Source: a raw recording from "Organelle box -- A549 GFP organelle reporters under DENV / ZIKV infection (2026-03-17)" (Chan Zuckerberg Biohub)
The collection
Live A549 human lung adenocarcinoma cells, each well carrying one GFP-tagged organelle marker, were filmed on a spinning-disk confocal in two uninfected wells, a Dengue-virus well and a Zika-virus well, to follow organelles over time with and without infection.

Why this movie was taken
It is one field of uninfected control well B1, one of 18 uninfected fields with this marker; nobody selected it for what it shows, and it may be uneventful. Left panel: GFP-tagged NPM1, a marker for the nucleolus, as a maximum projection that may not span the whole cell depth, shown with gamma 0.7; the brightest parts can saturate. Right panel: label-free phase of the same field, one plane, reconstructed from brightfield. Scale 0.353 µm per pixel. There are only 5 frames, at 0, 6, 12, 18 and 24 h after the first frame, so cells can move, divide or detach unseen between frames. In the infected wells, filming began a few hours after virus was added; no dose is given. Bleaching, drift and focus are not corrected. Fields of one well may overlap and are not independent replicates.

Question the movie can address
Without virus, what happens over 24 h to the NPM1 signal, and to the number, shape and arrangement of the cells?

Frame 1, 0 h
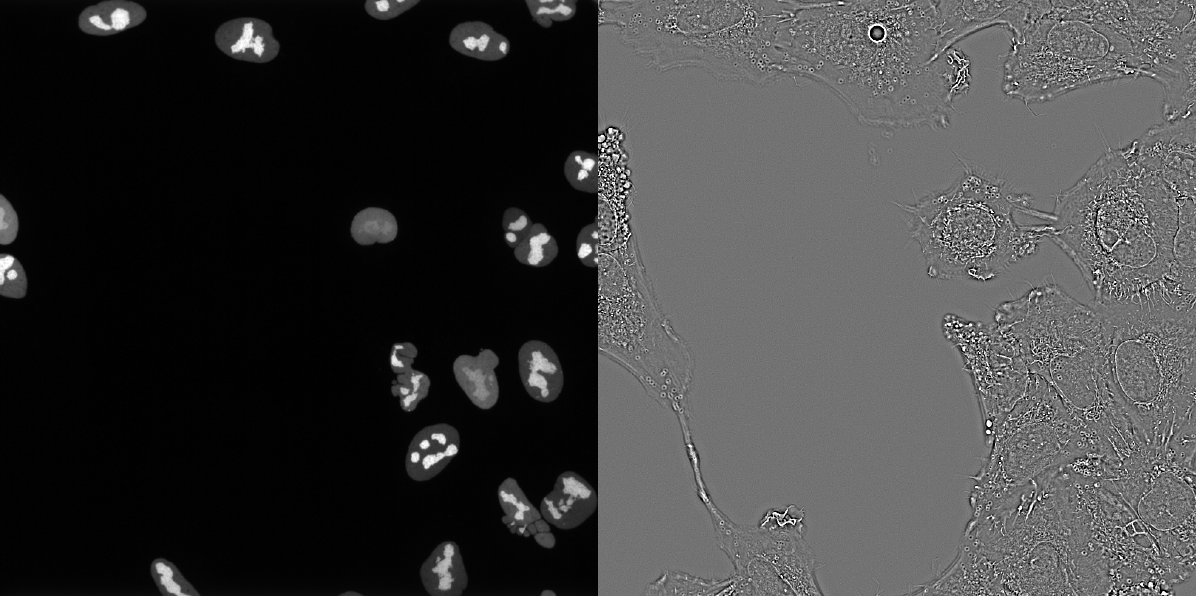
These are living A549 lung carcinoma cells, with GFP-NPM1 reporting how their nucleoli are organised. NPM1 (nucleophosmin) is an abundant protein of the nucleolus's outer granular component, where it binds rRNA and ribosomal proteins and supports late ribosome assembly. In other work it behaves as part of a liquid-like condensate, exchanging with the nucleoplasm and dispersing in mitosis or when rRNA synthesis is disturbed. This uninfected well shows how much nucleoli, cell number and arrangement vary over 24 h without virus.

The culture is subconfluent: roughly twenty whole or partial nuclei belong to flat, spread cells bordering an open space of about half the field, and one cell trails a long, thin process across it. Most nuclei concentrate NPM1 in one to several irregular, lobed nucleoli about four to nine times brighter than the nucleoplasmic pool, consistent with active ribosome production.

Three nuclei differ: one in the isolated cell at the gap, one bearing a bud, and one cut by the field edge. Their NPM1 is more nucleoplasmic and their nucleoli are only about twice as bright as it. The isolated cell is still spread, so it is not in rounded metaphase; nucleolar stress, a cell-cycle transition or different expression could explain it. Several nuclei are lobed or accompanied by small nuclear fragments, probably from earlier chromosome missegregation. Their retained nucleoli argue against late apoptosis.

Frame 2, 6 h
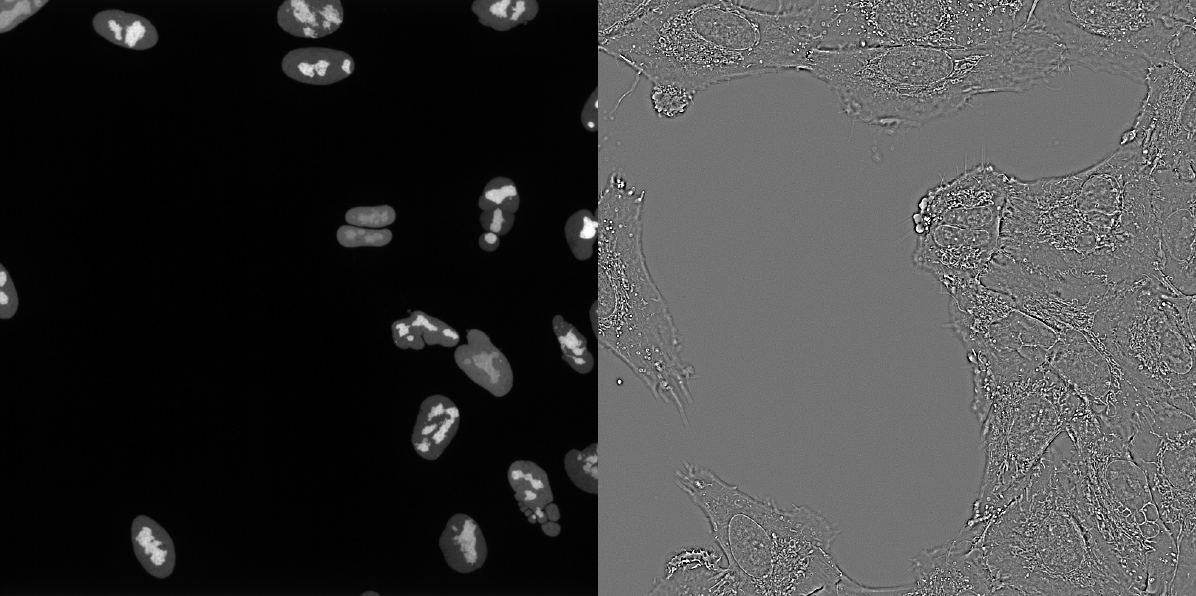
The isolated cell at the gap has probably divided: two slender, parallel nuclei now lie where its single nucleus was, each with several faint nucleoli. Mitosis itself fell between frames, and a binucleate cell from failed cytokinesis is not excluded. The pair now touches the neighbouring sheet.

Both new nuclei keep the high nucleoplasmic NPM1 and weak nucleolar contrast, and the budded nucleus keeps them too. This persistence weakens a brief cell-cycle transition as the cause and favours a lasting difference in NPM1 retention or tagged-protein expression.

Elsewhere, nucleoli remain bright but change shape. In one oval nucleus, compact bodies have become ragged, elongated ones, probably through fusion and chromatin movement. Lobed nuclei also rearrange while retaining nucleoli, so these cells have tolerated their abnormal nuclei for 6 h.

At the gap, the thin process no longer links the left cell to the lower one; each has a separate edge, suggesting detachment and retraction as the cells migrate.

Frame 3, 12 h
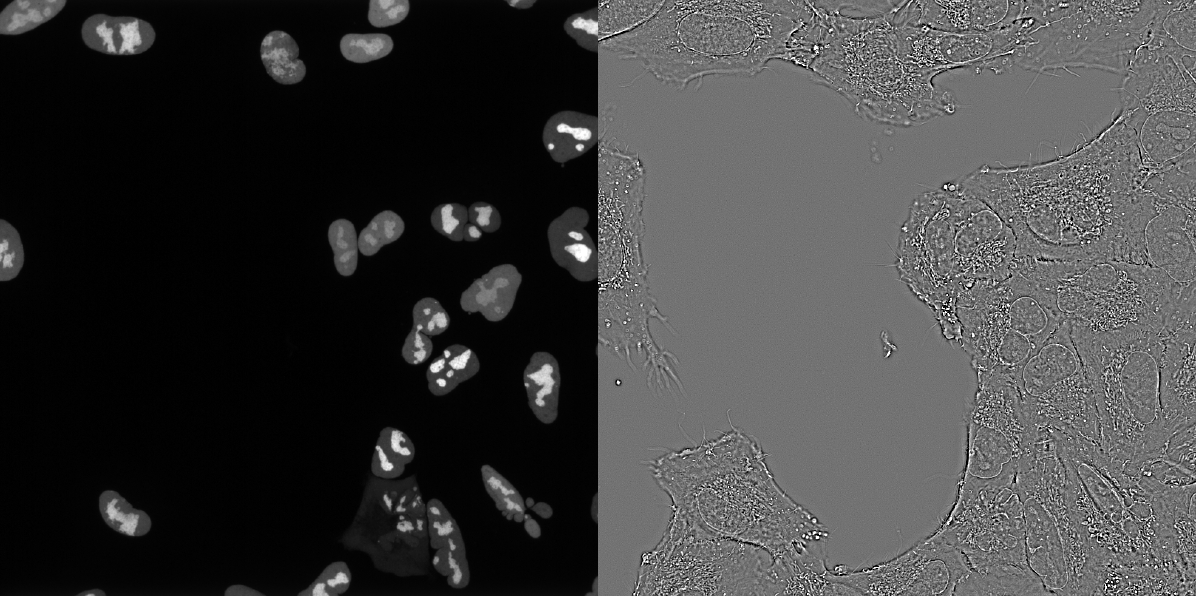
One cell in the lower sheet has lost the separation between nucleus and cytoplasm: dim NPM1 fills its angular cell body around many small, bright nucleolar pieces. Outlines of several nuclear lobes remain, but most of their nucleoplasm is hardly brighter than the cytoplasm. Dispersal in mitosis would give a similar leak, but the cell is spread rather than rounded and the pieces persist, so rupture of a fragile or fragmented nuclear envelope is more likely; an abnormal mitotic exit that left a multilobed nucleus is the main alternative. Its earlier nucleus cannot be identified with confidence across the gap between frames.

The weak-contrast pair still lies side by side, with no clear border between the two in the label-free view, so newly divided sisters pressed together and one binucleate cell remain possible. Each nucleus has grown from roughly 115 to 160 µm², as expected of nuclei entering interphase after a division. The pair and the budded nucleus keep their high nucleoplasmic NPM1, further evidence for a lasting difference. They are not alone: three nuclei along the upper edge, two of them new to view, show the same pattern.

Multilobed and fragmented nuclei also persist with NPM1-rich nucleoli. Roughly five more whole or partial nuclei are in view, through division, migration into the field, or both. The sheet's free edge is now smoother and bows inward, probably under actomyosin tension, but the gap remains open.

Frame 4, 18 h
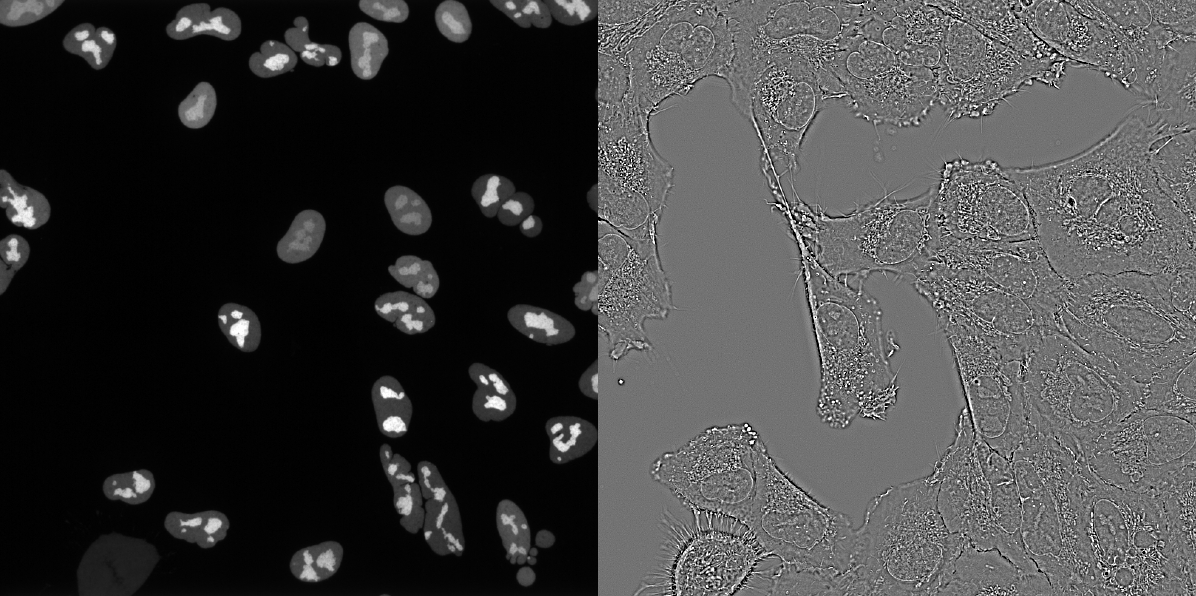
A cell at the lower left is in mitosis, probably metaphase: it has rounded up on radiating retraction fibres, and its NPM1 is dim and diffuse, with no nucleoli. A narrow, jagged bar across its middle excludes NPM1, as chromosomes aligned on a plate seen edge-on would. Nucleolar disassembly is expected, since mitotic kinases shut down rRNA synthesis and release NPM1. In other human cells some NPM1 coats mitotic chromosomes (PMC4032110), but no bright coat is resolved here. The spread, leaky cell seen at 12 h looked quite different.

That leak is gone. A lobed nucleus with nucleoli and little cytoplasmic signal lies there now, probably the same cell after envelope resealing and re-import, although a missed late mitosis or replacement by a neighbour is possible.

The two weak-contrast nuclei have moved apart and now lie in visibly separate cells, which favours the division inferred at 6 h. Both have grown to over 200 µm² and keep high nucleoplasmic NPM1, as an inherited trait would predict. About nine nuclei now share that pattern, including a loose group near the upper edge.

Cells have migrated into the gap, forming a bridge joined by a taut process that divides the open space, which has shrunk from about 40% to 26% of the field. More nuclei are in view, and fragmented ones still hold nucleoli.

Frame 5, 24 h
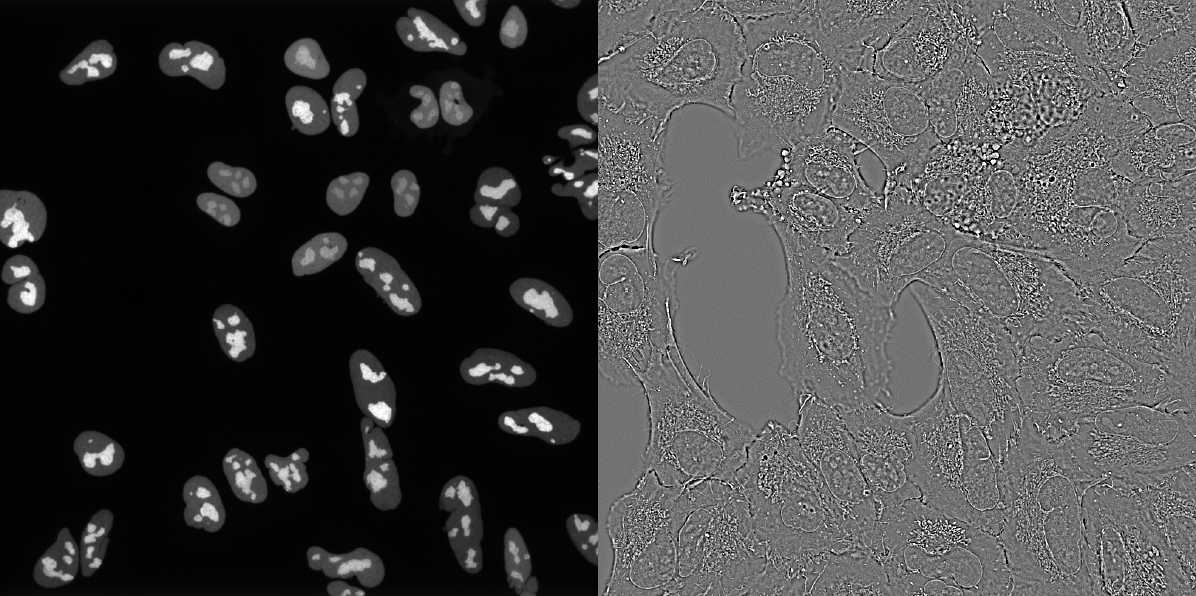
The culture keeps proliferating and spreading: roughly 40 whole or partial nuclei are now in view, up from about 32, and cells have cut the open space from about 26% to 10% of the field, leaving separated gaps.

Near where the two weak-contrast cells lay, there are now two pairs of smaller nuclei, about 125–160 µm² each against just over 200 µm² before, with the same high nucleoplasmic NPM1 and nucleolar contrast. Both cells probably divided between frames, which further supports the division inferred at 6 h and heritable NPM1 expression or retention. Two nuclei with reformed nucleoli near the former mitotic cell are probably its daughters.

Near the top, two small, facing, kidney-shaped nuclei hold bright nucleoplasmic NPM1 with weak nucleoli, within a faint cytoplasmic haze and a very granular cell body. Late mitotic exit with incomplete re-import is the likelier reading: the nuclei are matched in size, about 120–130 µm², and already much brighter than the cytoplasm. Their weak nucleoli could also be inherited from the weak-contrast cells seen near there at 18 h. A stressed, leaky binucleate cell is not excluded.

Most interphase nuclei retain strong nucleoli. One keeps its two widely spaced nucleoli, and lobed nuclei persist. At the field edge a jagged, fragmented nucleus still carries bright nucleolar bodies, so considerable nucleolar and nuclear variation is compatible with growth without virus.

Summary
NPM1 concentrates in nucleoli, where ribosomes are assembled, and is expected to disperse when mitosis shuts rRNA synthesis down. At 0 h, most of about twenty nuclei held bright, irregular nucleoli above a dim nucleoplasmic pool, in spread cells around a large gap; three had high nucleoplasmic NPM1 and weak nucleoli. The number changed little by 6 h, but the isolated, weak-contrast cell had become a closely spaced pair. At 12 h, one spread cell showed NPM1 throughout its body while keeping nucleolar pieces, probably because its nuclear envelope had ruptured. At 18 h, that leak was gone and a rounded cell on retraction fibres had dispersed NPM1 without nucleoli, around an NPM1-poor bar that is probably its metaphase plate: the one clear mitosis. The weak-contrast pair had separated. By 24 h, about 40 nuclei were in view, cells had migrated into much of the gap, and the weak-contrast cells had probably divided again. Throughout, most interphase cells rebuilt or reshaped their nucleoli without losing them, including cells with lobed or fragmented nuclei.

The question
Largely answered for this field. Most interphase cells keep NPM1 in bright nucleoli in every frame, although nucleolar shape and contrast vary; cytoplasmic dispersal is rare (12, 18 and 24 h). Total NPM1 signal about doubles, in step with the nuclei, so signal per nucleus stays roughly constant. Well under 1% of nuclear area reaches the display ceiling, but uncorrected bleaching and focus could still mask small changes. Whole or partial nuclei rise from about 20 at 0 and 6 h to roughly 25, 32 and 40 at 12, 18 and 24 h, through division, entry into the field, or both. Cells stay mostly flat, bridge the gap at 18 h and nearly close the sheet: open space falls from about 50% of the field to 44, 40, 26 and 10%. Six-hour gaps hide most divisions and any losses, and one field cannot represent the well.

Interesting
1. High nucleoplasmic NPM1 with weak nucleoli marks a distinct group: three nuclei at 0 h, about nine at 18 and 24 h. It seems to pass through two divisions (0–6 and 18–24 h). Whole nuclei of this group do not hold more GFP in total than their neighbours, so weaker nucleolar retention explains it better than overexpression. Such cells also occur in other uninfected fields. I am confident of the pattern, moderately sure of the lineage and less of the cause. Filming every 10 minutes, then staining endogenous NPM1 and measuring rRNA synthesis, would test it.

2. Some nuclear fragments contain NPM1-rich bodies (each lobe of one three-lobed nucleus, 6–24 h), while small ones beside the lower-right nucleus mostly look uniform (0, 12 and 18 h). They may lack rDNA-bearing chromosomes or be transcriptionally silent. The difference is fairly clear, its cause a guess. rDNA FISH with lamin and UBF staining would separate these.

3. NPM1 leaks into a spread cell at 12 h, with a fainter haze around two facing nuclei at 24 h. The first suggests envelope rupture with later repair, because nuclear lobes stay visible but hardly brighter than the cytoplasm; the second is more likely mitotic exit, since other uninfected fields show similar hazy pairs of nuclei. My confidence is moderate. Rapid imaging with an NLS reporter, cGAS or BAF as rupture markers and a chromatin label would decide.

